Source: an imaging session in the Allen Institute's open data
# One patch of visual cortex, two ways of seeing the same pictures

For an hour a mouse watched eight well-known pictures flash on a screen. Eight times it broke into a run, and eight times it settled again, working for water throughout. The excitatory cells in the upper layers of its primary visual cortex handled the same pictures differently in the two conditions.

During running they fired at each picture and fell nearly silent in between. During stillness spontaneously active cells filled the blank gaps, and the strength of the visual response rose and fell every three seconds with the mouse's own licking. The biggest surprise was that the textbook boost that running gives to visual responses wore off. It was twofold at the start and had gone after twenty to thirty minutes, while the silence between pictures lasted the whole hour.

## The circuit and the experiment

Layer 2/3 of primary visual cortex receives visual input through layer 4 and passes it to higher areas. Its excitatory cells fire sparsely, held back by local inhibitory cells. Two kinds matter here: somatostatin cells, which inhibit excitatory dendrites, and VIP cells, which inhibit somatostatin cells. Axons releasing acetylcholine and noradrenaline adjust the circuit as the animal's alertness changes.

This Allen Institute session followed 426 excitatory cells, 175 micrometres deep, in a 101-day-old female mouse. The cells made the slow calcium indicator GCaMP6s. Activity below means calcium transients, sharp brightenings of a cell body that probably mark bursts of spikes. Rates are transients per cell per minute, within the stated time window. The neuropil, the mesh of axons and dendrites around the cells, gives a separate, pooled signal.

A picture appeared for a quarter of a second, followed by half a second of grey. It repeated until it changed to another, and a lick just after the change earned water. Early licks postponed the change. Occasionally a flash was left out. The mouse had seen these pictures in 14 earlier sessions. Five minutes of grey screen came before and after the task, and a short film closed the session.

The mouse spent about 26 minutes in running spells, with its pupil 27% wider, and about 29 minutes still. The still mouse was more impulsive. It caught 33 of 35 changes when still and 54 of 87 when running. But after three seconds without licking, it also licked at 46% of unchanged pictures when still, against 15% when running. It earned water about half as fast when still.

The cells were sparing with these familiar pictures. A repeated flash drew a transient from about three of the 426. Over the hour, 182 cells (43%) proved to be timed to the picture, most peaking 0.2 to 0.3 s after its onset. These "picture cells" were selective: the favourite picture typically drew 39% of a cell's response on separate trials, where no preference would give 12.5%. Near silence did not always mean blindness. The 91 cells with fewer than ten transients in the whole task became, as a group, ten times more active during the film, though many stayed silent.

## 1. Running empties the gaps, and the effect outlasts the run

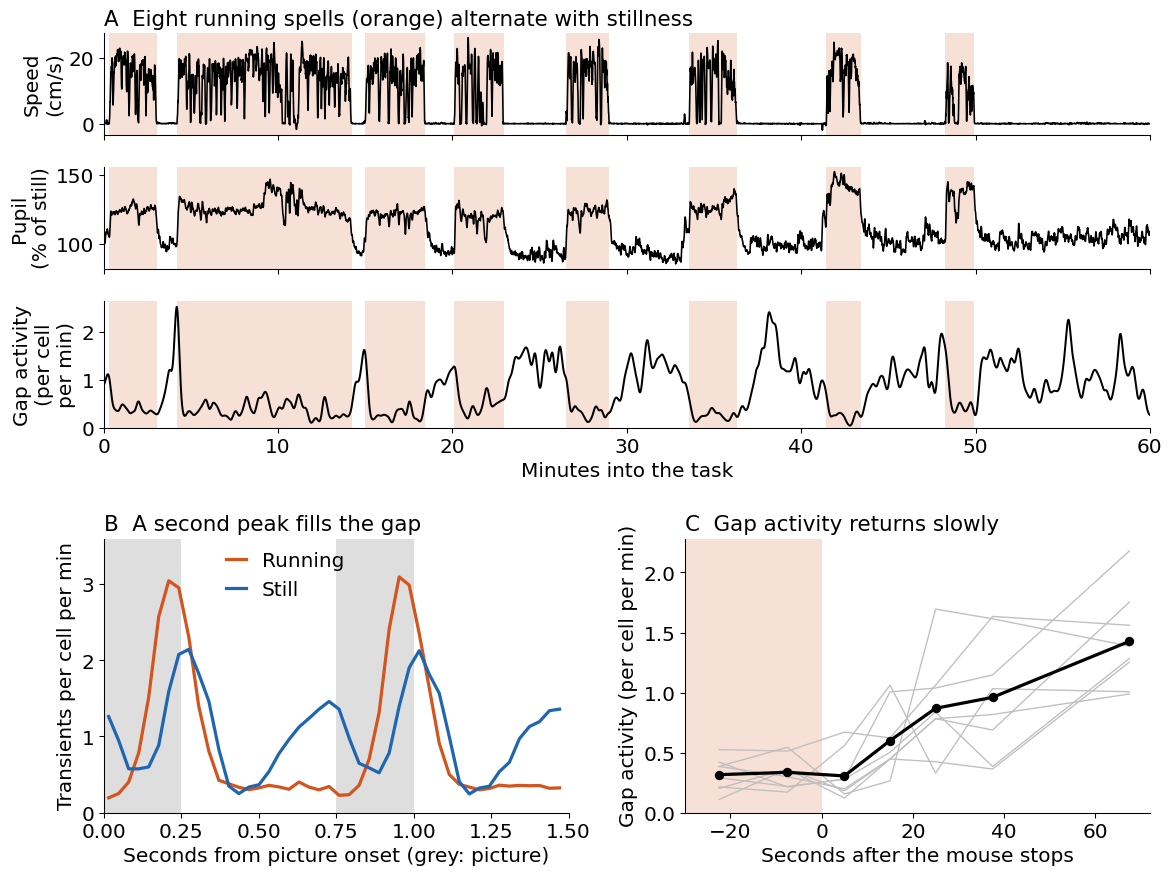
During running, the population had one peak of activity per flash. During stillness it had two, the second building through the grey gap until the next picture arrived (panel B). In the last 0.2 s of the gap, cells fired at a rate of 1.14 in stillness and 0.33 in running. Every still spell (0.86 to 1.36) exceeded every running spell (0.23 to 0.47; panel A). Other measures of activity gave differences of about twofold or more.

Averaged over the hour, total activity was similar in the two states, 1.01 against 0.88, but in the second half running more than halved it. The quieting needed no pictures: on the plain grey screen, the rate was 0.86 in stillness and 0.44 in running. It also held at moments far from any lick.

Nor did it follow the legs closely. Gap activity usually stayed high for the first five seconds of a run. In brief pauses within a running spell, the pupil stayed wide and gap activity stayed low, at about 0.5. When a spell ended, gap activity remained at 0.31 for the first ten seconds, reached 0.61 in the next ten and 0.88 in the ten after that (panel C). The pupil narrowed over the same half minute.

That is too slow for a copy of a motor command, and suits a lingering chemical signal. In other mice, arousal suppresses spontaneous firing even without locomotion (Vinck and colleagues, 2015), and acetylcholine axons quieten slowly after a run, in step with the pupil (Reimer and colleagues, 2016). Acetylcholine is therefore a good candidate, although it was not measured here.

## 2. Spontaneously active cells fill the gap, and pictures switch them off

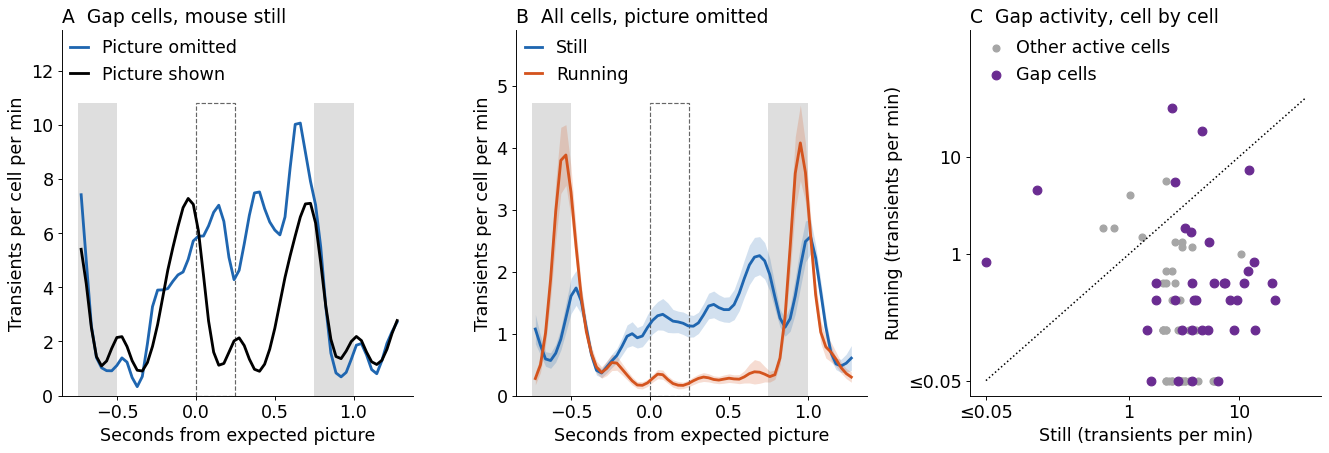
Thirty-six cells (8%) fired preferentially in the gap, supplying about 45% of its transients in stillness. The trait was stable: of those identified in one half of the trials, 92% still leaned towards the gap in the other half. These "gap cells" lay scattered among the picture cells. In stillness their rate climbed to about 7.5 by the end of the gap, then fell to about 1 within 0.15 s of picture onset (panel A, black; grey bands mark pictures). They cared little which picture was being shown. The favourite accounted for only 17% of their gap activity.

They were also unusually active when there was nothing to see. This 8% of the population produced 38% of all transients while the mouse sat before the grey screen. Across all cells, grey-screen activity predicted gap activity well (rank correlation 0.62) and the picture response during running poorly (0.19).

Pairs of active cells told the same story. The pattern of which pairs fluctuated together on the grey screen partly reappeared in the gaps (correlation 0.36), and even in the trial-to-trial variation of picture responses during stillness (0.32). It was faint during running (0.11), and almost unrelated to whether two cells liked the same pictures (0.03). By this rough test, spontaneous activity showed no sign of rehearsing the learned pictures. It looked like a separate pattern that carried on underneath them.

Running lowered gap activity in 31 of the 36 gap cells, most of them by more than 90% (panel C). Five did the opposite. One rose from 2.5 to 32 transients a minute, so the quiet of running has a few loud exceptions.

The likely mechanism is that each picture recruits broad inhibition, which only well-driven cells overcome, and that spontaneously active cells recover as it decays. Recovery may not be everything, since gap cells fired more in the late gap than on the grey screen (6.2 against 3.8). A rebound, or the task's frequent licking, could add the rest. Garrett and colleagues (2020) found such ramps before familiar pictures to be common in VIP cells but rare in excitatory cells. This session suggests that how rare they look depends on how much the mouse runs.

## 3. A missing picture raises activity only in stillness

When a flash was omitted during stillness (dashed box in the figure above), gap cells simply carried on. They fired at 5.9 in the window where a picture would have held them to 1.5. The population showed no sharp response at the moment the picture was due. This agrees with electrical recordings in the same task, where firing ramps through an omission without a break (Nitzan and Buzsáki, 2025).

A broader surge came late, 0.55 to 0.75 s after the picture was due. Across 82 omissions in stillness, the population reached 2.09, against 1.14 in an ordinary gap. Across 70 omissions during running, nothing happened: 0.34 against 0.33 (panel B). The returning picture also drew a larger response than the one before the omission in stillness (1.8 against 1.1), but not reliably during running.

The late surge need not signal violated expectation, since cells freed from inhibition for longer may simply fire more. It may also be linked to what the mouse did next. Among omissions with no lick beforehand, it averaged 2.9 on the 28 where the mouse then licked at the returning picture, and 1.0 on the 14 where it did not. A few large surges carried that difference, which could be chance. My guess is that the long blank sometimes startled the still mouse into alertness, which both excited the cortex and prompted the lick.

## 4. In stillness, stray licks come with a second of stronger picture responses

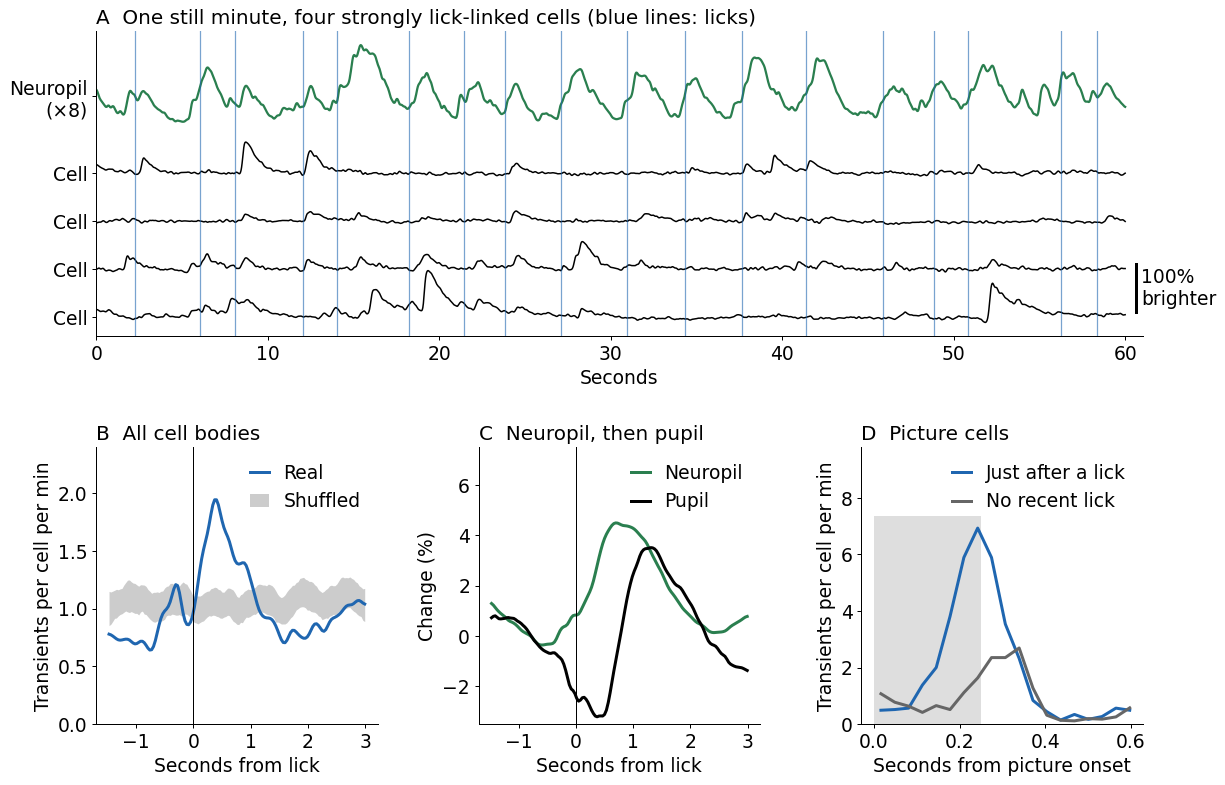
The still mouse licked about every 3.0 s, usually just once or twice and without reward. The cortex rose and fell with this habit (panel A). Across 487 such occasions, the population rate doubled, from 0.78 before the lick to 1.63 after it, peaking at 0.4 s. Licks shuffled to the same point of other flash cycles gave 1.03, so the rhythm of the pictures does not explain it (panel B). The neuropil brightened by 4.6%. The pupil dipped and then widened, peaking at 1.3 s (panel C).

Seventy-eight cells (18%) rose reliably, where chance would give about four, and only five fell. The risers included 17 of the 36 gap cells and 38 of the 182 picture cells. As a group they also rose after licks on the plain grey screen, from 1.4 to 3.5. But there neither the whole population nor the neuropil rose reliably, so the full wave appeared only during the task. During running, the population's rise was weaker, from 0.79 to 1.16.

The wave changed how pictures were received. When a flash came within 0.6 s after a lick, picture cells answered their favourite picture at a rate of 14.0, against 6.0 with no recent lick. Their responses to other pictures grew by a similar factor, from 0.84 to 2.2, as if a volume control had been turned up. The response also peaked about 0.1 s sooner (panel D). The picture's identity could be read from the population on 81% of flashes just after a lick, and on 51% of flashes far from one.

Movement of the tissue is an unlikely cause. The brain shifted by less than a micrometre at a typical lick, and neither larger shifts nor larger eye movements brought larger waves. Nor did more licking bring more firing. Rewarded bouts in stillness, with around 19 licks, raised the rate only from 0.78 to 0.98, although they did brighten the neuropil.

Nearly nine in ten stray licks came with a small jolt of the running wheel, so the mouse moved its body as well as its tongue. The wave probably reflects that movement, or a brief pulse of arousal that accompanies it. Quick pupil dilations are known to follow bursts in noradrenaline axons (Reimer and colleagues, 2016). Oddly, the cortex responded best just after the mouse had acted, too late to guide that lick.

## 5. The boost from running wears off within the hour

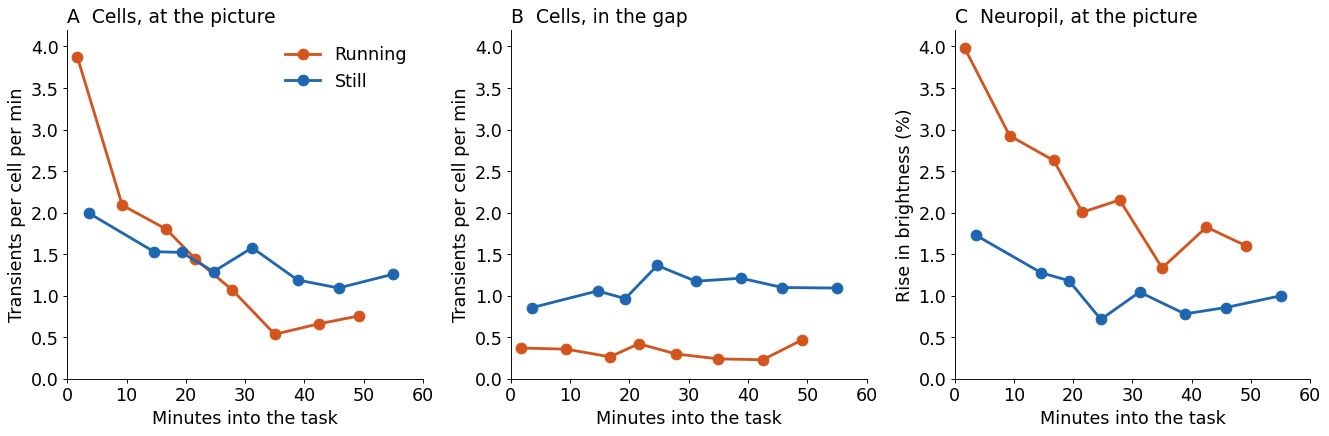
In the first running spell, cells answered repeated pictures at a rate of 3.9, twice the 2.0 of the still spell that followed. By the last three running spells the rate was 0.5 to 0.8, below the 1.1 to 1.3 of the neighbouring still spells (panel A). Allowing for which pictures were shown, the running response halved in roughly 17 minutes, though up to 30 would fit. The still response declined far less, and the two crossed at about 20 minutes, or about 30 away from licks.

Individual cells changed sides. In the first four running and still spells, 103 of the 182 picture cells were at least twice as active at the picture during running, and 31 were less than half as active. In the last four, those counts were 33 and 94. Of 129 cells with frequent running responses, 120 weakened during running, but only 62 weakened during stillness, about what chance would give. Calling a cell "enhanced by running" thus described a time in the session as well as a cell. The decline was uneven across pictures: per half hour, one lost nearly 90% of its response and another less than 20%.

A fading recording does not fit. Gap activity held steady in both states (panel B). Grey-screen activity in stillness was no lower after the task than before it, and the weakened cells' transients kept their size. Late running was nearly as fast as early running (13.0 against 13.7 cm/s), the pupil was slightly wider, and the mouse caught a similar share of changes (58% against 62%).

The loss of the boost is firmer than its reversal. Responses in stillness include spontaneous firing and lick waves. Away from licks, the late running and still responses were close, at 0.70 and 0.83, whereas early they had been 2.14 and 0.90. The neuropil response during running also shrank, from 4.0% to 1.6%, but always stayed above that in the neighbouring stillness (panel C). Running may therefore have kept strengthening the input, or weak local firing, while it brought fewer cells to the point of bursting.

Running is thought to boost responses partly through VIP cells releasing excitatory cells from inhibition (Fu and colleagues, 2014), although the effect depends on visual context (Pakan and colleagues, 2016). Visual responses are also known to habituate over minutes (Chaloner and Cooke, 2022). One guess is that repetition gradually strengthens an inhibition that running also engages. Another is that the boost depends on thirst, which presumably waned as the mouse drank. This session cannot separate the two.

## 6. Running keeps the picture readable with far less activity

Despite the loss, the running cortex remained the better reporter. On trials set aside for testing, the population identified which of the eight pictures was on screen on 93% of running flashes in the first 20 minutes, and 80% in roughly the last half hour. In stillness it managed 68% early and 63% late. Chance is 12.5%. The exact scores depend on how the signal is read, but running stayed ahead.

Late in the session, picture cells answered their favourite picture about as strongly during running as during stillness (7.3 against 8.7). But they fired much less at the other pictures (0.5 against 1.4). Favourite thus exceeded the rest about fourteenfold in running and sixfold in stillness. Less unrelated firing probably explains only part of the benefit. Just after a lick, when it was busiest, the still cortex was about as readable as the late running cortex. Stillness lost its ground in the troughs between licks.

## 7. The previous picture and the previous reward shape the next response

A changed picture drew 1.9 times the response of later repeats of that same picture, and could be identified on 99% of changes. Most of the adaptation took one flash. After changes that the running mouse ignored, the rate went from 3.1 to 2.0 and stayed there. This is the familiar pattern expected if recently used synapses weaken while fresh ones respond fully.

During running spells, caught and missed changes drew similar responses, both about 3. The misses may therefore have arisen beyond this patch of cortex, though a modest difference could have gone undetected.

What followed was very different. When the running mouse stopped to drink, the next flash drew a rate of only 0.35, against 2.06 after a miss, although the eye stayed open. Stopping explains part of this, since unrewarded pauses lowered the response to 1.0. The collapse was absent when the mouse was already still. So picture responses fell within a second of stopping, whereas gap activity took tens of seconds to return.

## What the session suggests

"Running" appears to bundle at least two influences on these cells. One amplifies picture responses, drops away quickly when the legs stop, and wears out over the hour. The other suppresses spontaneous firing, lingers after the run, and does not wear out. Without them the circuit is far from idle. Its spontaneously active cells fill the gaps, and its sensitivity pulses with the animal's small actions.

This is one field of view in one mouse, with eight changes of state in each direction. The eye rested in a different position during running, and well-driven cells kept their favourite picture across states only 31% of the time, against about 60% within a state. Some differences in picture responses may thus reflect a shifted view, though that cannot easily explain the grey-screen results. Single spikes were probably missed, so a cell that seemed to fall silent may only have stopped bursting. No inhibitory cells or modulatory axons were identified, and their proposed roles remain hypotheses.

